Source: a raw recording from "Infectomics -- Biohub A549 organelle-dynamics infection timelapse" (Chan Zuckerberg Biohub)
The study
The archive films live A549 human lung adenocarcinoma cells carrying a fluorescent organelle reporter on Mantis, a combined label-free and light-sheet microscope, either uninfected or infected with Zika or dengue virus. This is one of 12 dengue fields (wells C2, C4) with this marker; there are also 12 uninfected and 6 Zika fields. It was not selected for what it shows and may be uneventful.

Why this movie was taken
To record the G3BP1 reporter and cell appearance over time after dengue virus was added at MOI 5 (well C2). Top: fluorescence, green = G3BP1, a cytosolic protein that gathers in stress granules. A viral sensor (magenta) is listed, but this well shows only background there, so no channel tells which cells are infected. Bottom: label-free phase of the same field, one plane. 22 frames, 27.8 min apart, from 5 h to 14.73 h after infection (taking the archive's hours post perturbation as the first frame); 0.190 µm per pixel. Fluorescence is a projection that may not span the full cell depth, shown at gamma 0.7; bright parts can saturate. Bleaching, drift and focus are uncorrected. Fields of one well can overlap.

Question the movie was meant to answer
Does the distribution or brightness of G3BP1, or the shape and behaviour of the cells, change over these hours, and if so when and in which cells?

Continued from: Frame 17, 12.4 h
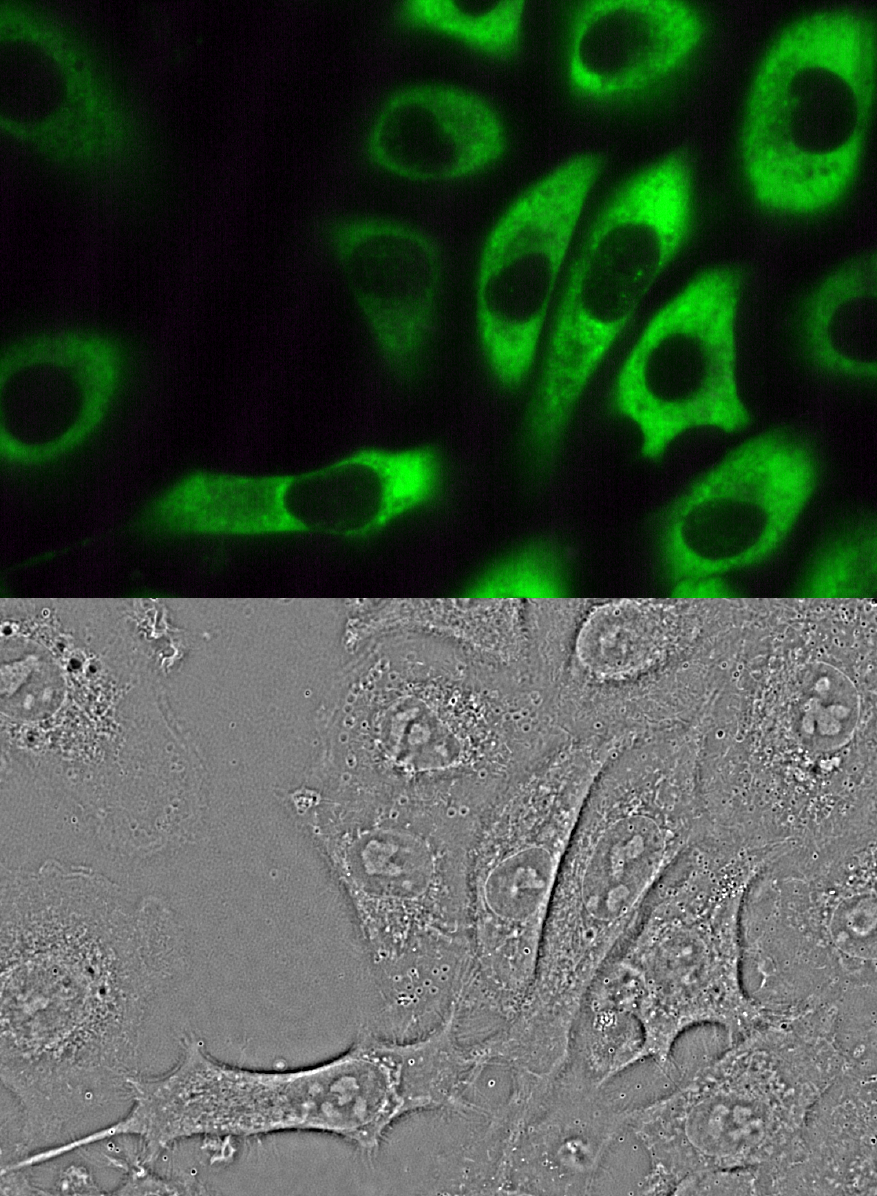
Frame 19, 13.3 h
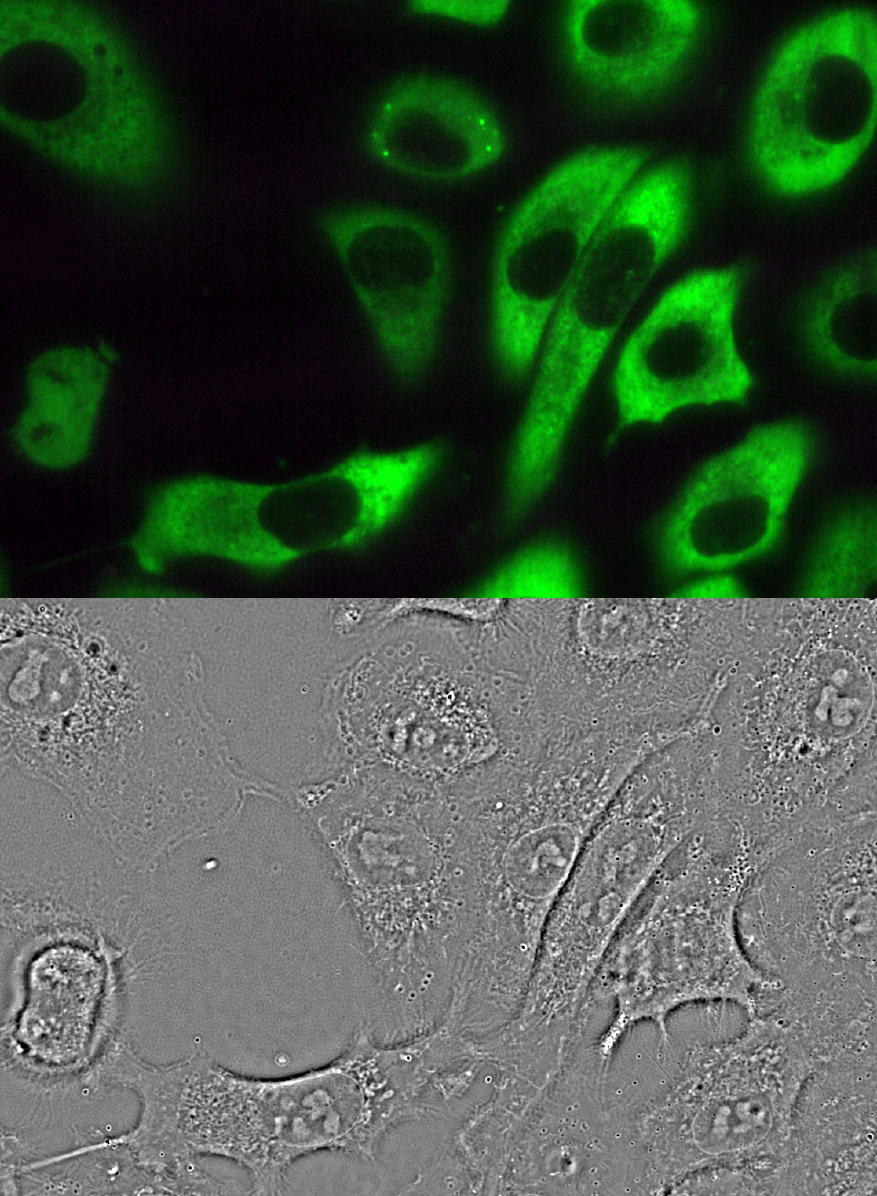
The first convincing granule-like G3BP1 response appears in one cell, the dim cell farther from the edge cell. Its cytosol is smooth at 12.4 h. By 12.9 h it holds roughly ten discrete spots, mostly in the vesicle-rich cytoplasm on one side of the nucleus, and by 13.3 h about four remain, at both ends of the nucleus. This fits small stress granules assembling within one interval, then dissolving, fusing or leaving the imaged depth. The nucleus begins to flatten on its vesicle-rich side as the spots appear. PKR activation by dengue RNA is one possible trigger; in other A549 cells with dengue 4, eIF2α phosphorylation rose only after 12 h [PMC10653888]. Other stresses could do the same, and most of the reporter stays diffuse. Its neighbours form none, so the response is cell-specific. Specks persist over the nucleus of the spindle cell's larger neighbour but lose the brightest spots, weakening their reading as growing condensates.

Across the gap, another cell enters division: still spread with a reporter-free nucleus at 12.9 h, it is rounded and waisted at 13.3 h, with G3BP1 throughout except two darker patches, probably separated chromatin in late mitosis. The edge cell's nucleus, stalled until 12.4 h, advances again by about 5 µm. The cell beyond the dividing one extends its lamella to meet the other dim cell's rough tip.

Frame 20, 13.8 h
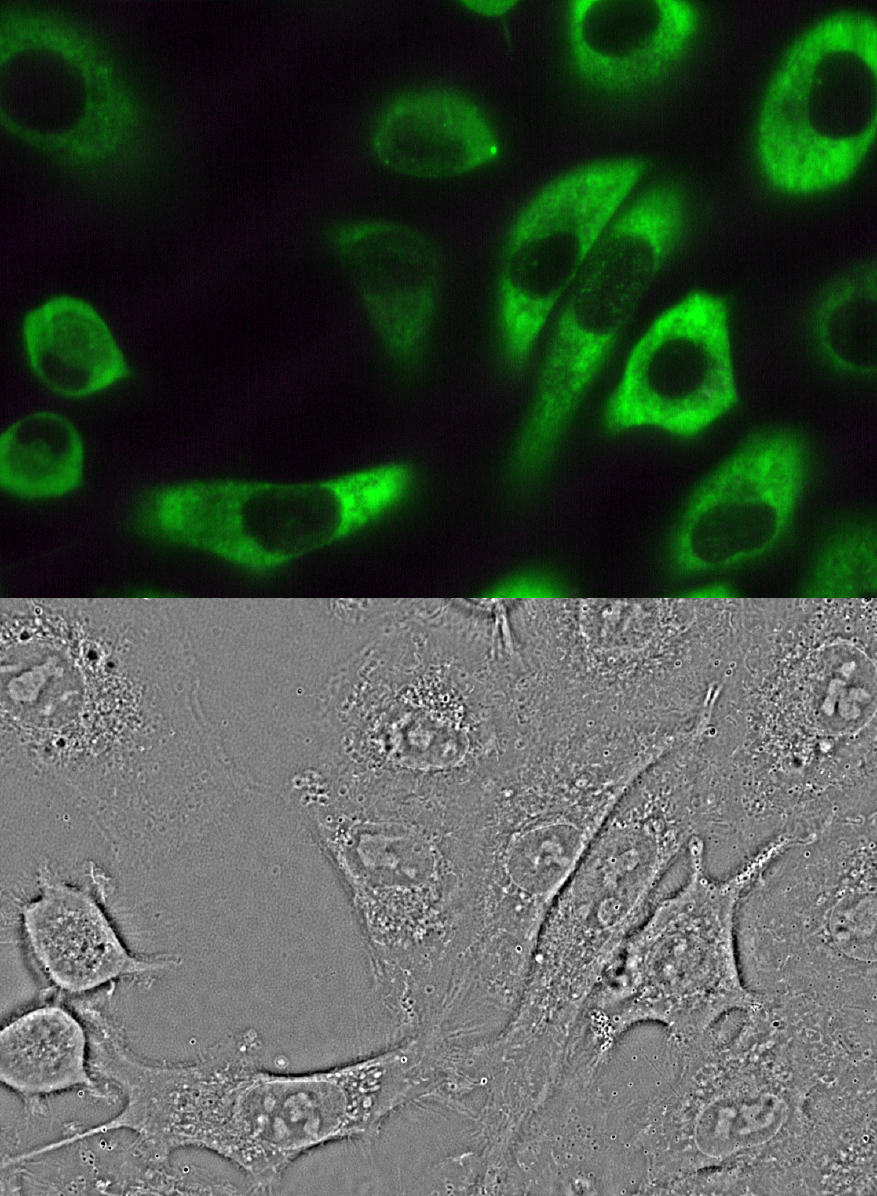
The dividing cell across the gap completes mitosis: two separate daughters now sit where one waisted cell stood, and G3BP1 is again largely excluded from a region in each. Their nuclear envelopes have therefore probably re-formed, within one interval as in the earlier division. Both stay rounded and fibre-tethered, though one already sends a process into the gap.

The granule response in the dim cell does not build. A bright spot remains at its pointed corner and a much fainter small one at the opposite end, with only specks elsewhere, and the rest of its G3BP1 is diffuse. Small granules may have dissolved or merged, but dimming in several cells suggests a change in sampled depth that could hide some. The corner spot could also be cytosol in a membrane fold. The cell's nucleus is now clearly flattened against its vesicle-rich cytoplasm.

Fine specks still cover the nucleus of the spindle cell's larger neighbour without growing, favouring thin cytosol or envelope folds over condensates. The edge cell's nucleus keeps advancing into the gap. The bright arched cell grows two slender processes, its G3BP1 still without granules. Infection remains untested.

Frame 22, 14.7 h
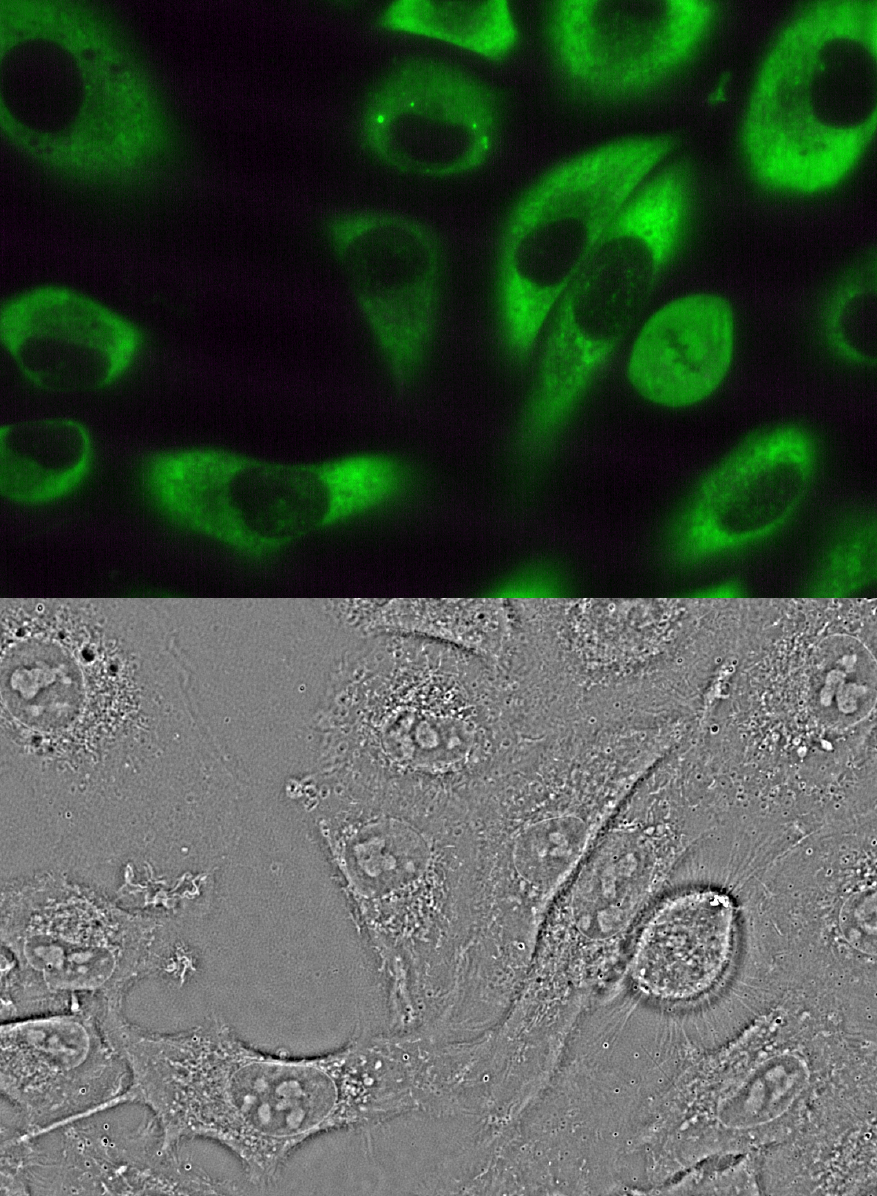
The bright arched cell enters mitosis, the third division seen here. At 14.3 h it is still spread with a nucleus that excludes G3BP1, but its cytosol has turned granular, with many small bright grains that were absent at 13.8 h. By 14.7 h it is round, tethered by radiating retraction fibres, and smooth again: G3BP1 fills it except for an irregular central bar. That fits nuclear envelope breakdown around chromosomes gathering or aligned in prometaphase or metaphase. The grains, seen in one frame, could be brief small condensates lost on mitotic entry, or cytosol squeezed between vesicles as the cell contracts. Its earlier retraction into arches may have been partly preparation for rounding. The daughters across the gap flatten, regain distinct nucleoli and extend ruffles.

In the dim cell, G3BP1 spots return: two near one corner at 14.3 h, then about half a dozen on both sides of the flattened nucleus at 14.7 h. This makes my membrane-fold reading less likely and favours a few small stress granules that persist or cycle, although sampled depth also changed. Specks now over a second cell's nucleus support the thin-cytosol or envelope-fold explanation there.

By the end, recurring discrete granules are confined to one cell, whose infection status is unknown.

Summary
G3BP1 is a cytosolic RNA-binding protein that condenses with stalled mRNAs into stress granules when translation initiation is blocked, for example after viral double-stranded RNA activates PKR. Here it stayed dispersed and outside interphase nuclei in nearly all cells from 5.0 to 14.7 h. The cells kept remodelling their adhesions. The edge cell sent a thin extension into the gap by about 7 h, filled its base with cytoplasm by 9.6 h, then moved its nucleus forward in two bouts. Others swapped processes, spread lamellae or retracted. One cell divided at 7.8–8.2 h and another at about 13.3 h, and a third was rounded in mitosis at 14.7 h, after its cytosol turned briefly granular at 14.3 h. G3BP1 mixed through each mitotic cell and was excluded again from the daughter nuclei that could be followed. In one dim cell, about ten small G3BP1 spots appeared at 12.9 h, fell to one bright and one faint spot at 13.8 h, and numbered about six at 14.7 h, probably small stress granules.

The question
The movie answers this partly. G3BP1 distribution changes convincingly and repeatedly in one interphase cell, the dim cell farther from the edge cell, starting between 12.4 and 12.9 h, with spots in every later frame. Most of its reporter remains diffuse, and changing sampled depth makes spot counts uncertain. Fine specks over other nuclei probably reflect thin cytosol or envelope folds. Shape and behaviour change throughout, through migration and division, without a shared onset. The brighter signal falls by roughly a third, but it also falls by about a fifth in an uninfected field, so bleaching probably contributes. The two uninfected fields checked also show migration and division, and no comparable burst of granules. In a dengue field from the other well, one cell with strong nuclear signal from the viral sensor forms many G3BP1 granules from 12.9 h, yet a more strongly sensor-positive cell forms none. The timing suits other work, in which dengue 4 raised eIF2α phosphorylation in A549 cells after 12 h, peaking at 24 h [PMC10653888]. A viral cause for the granules is therefore plausible, but no channel identifies infected cells here, so it is not shown.

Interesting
1. The granule-forming cell's nucleus deforms as the granules appear: smooth and oval until 12.4 h, it is flattened against vesicle-rich cytoplasm from 12.9 h. In other work, flavivirus replication compartments draw ER together beside the nucleus [PMC10754076], and such a mass might press on it. Crowded organelles are an alternative, and uninfected fields contain many indented nuclei. I am fairly sure of the timing; confidence in a viral link is low. Staining for dengue NS3, double-stranded RNA and eIF4G after imaging, with uninfected controls, would test it.

2. Another cell's nucleus was slightly dented at 5.0 h, deeply notched at 7.3 h and rounder at 8.2 h, so the deformation was reversible. I am fairly sure of the change, less of its cause. Imaging lamin with microtubules or actin, and acutely perturbing each, could identify the force.

3. The edge cell moved in sequence: extension, cytoplasmic filling, then nuclear advance of about 20 µm from 9.6 to 14.7 h, with a pause from 11.0 to 12.4 h. This suggests that rear contraction helps move its contents forward, perhaps in pulses. The sequence is clear, the mechanism a guess. Myosin II inhibition with a volume marker would test it.

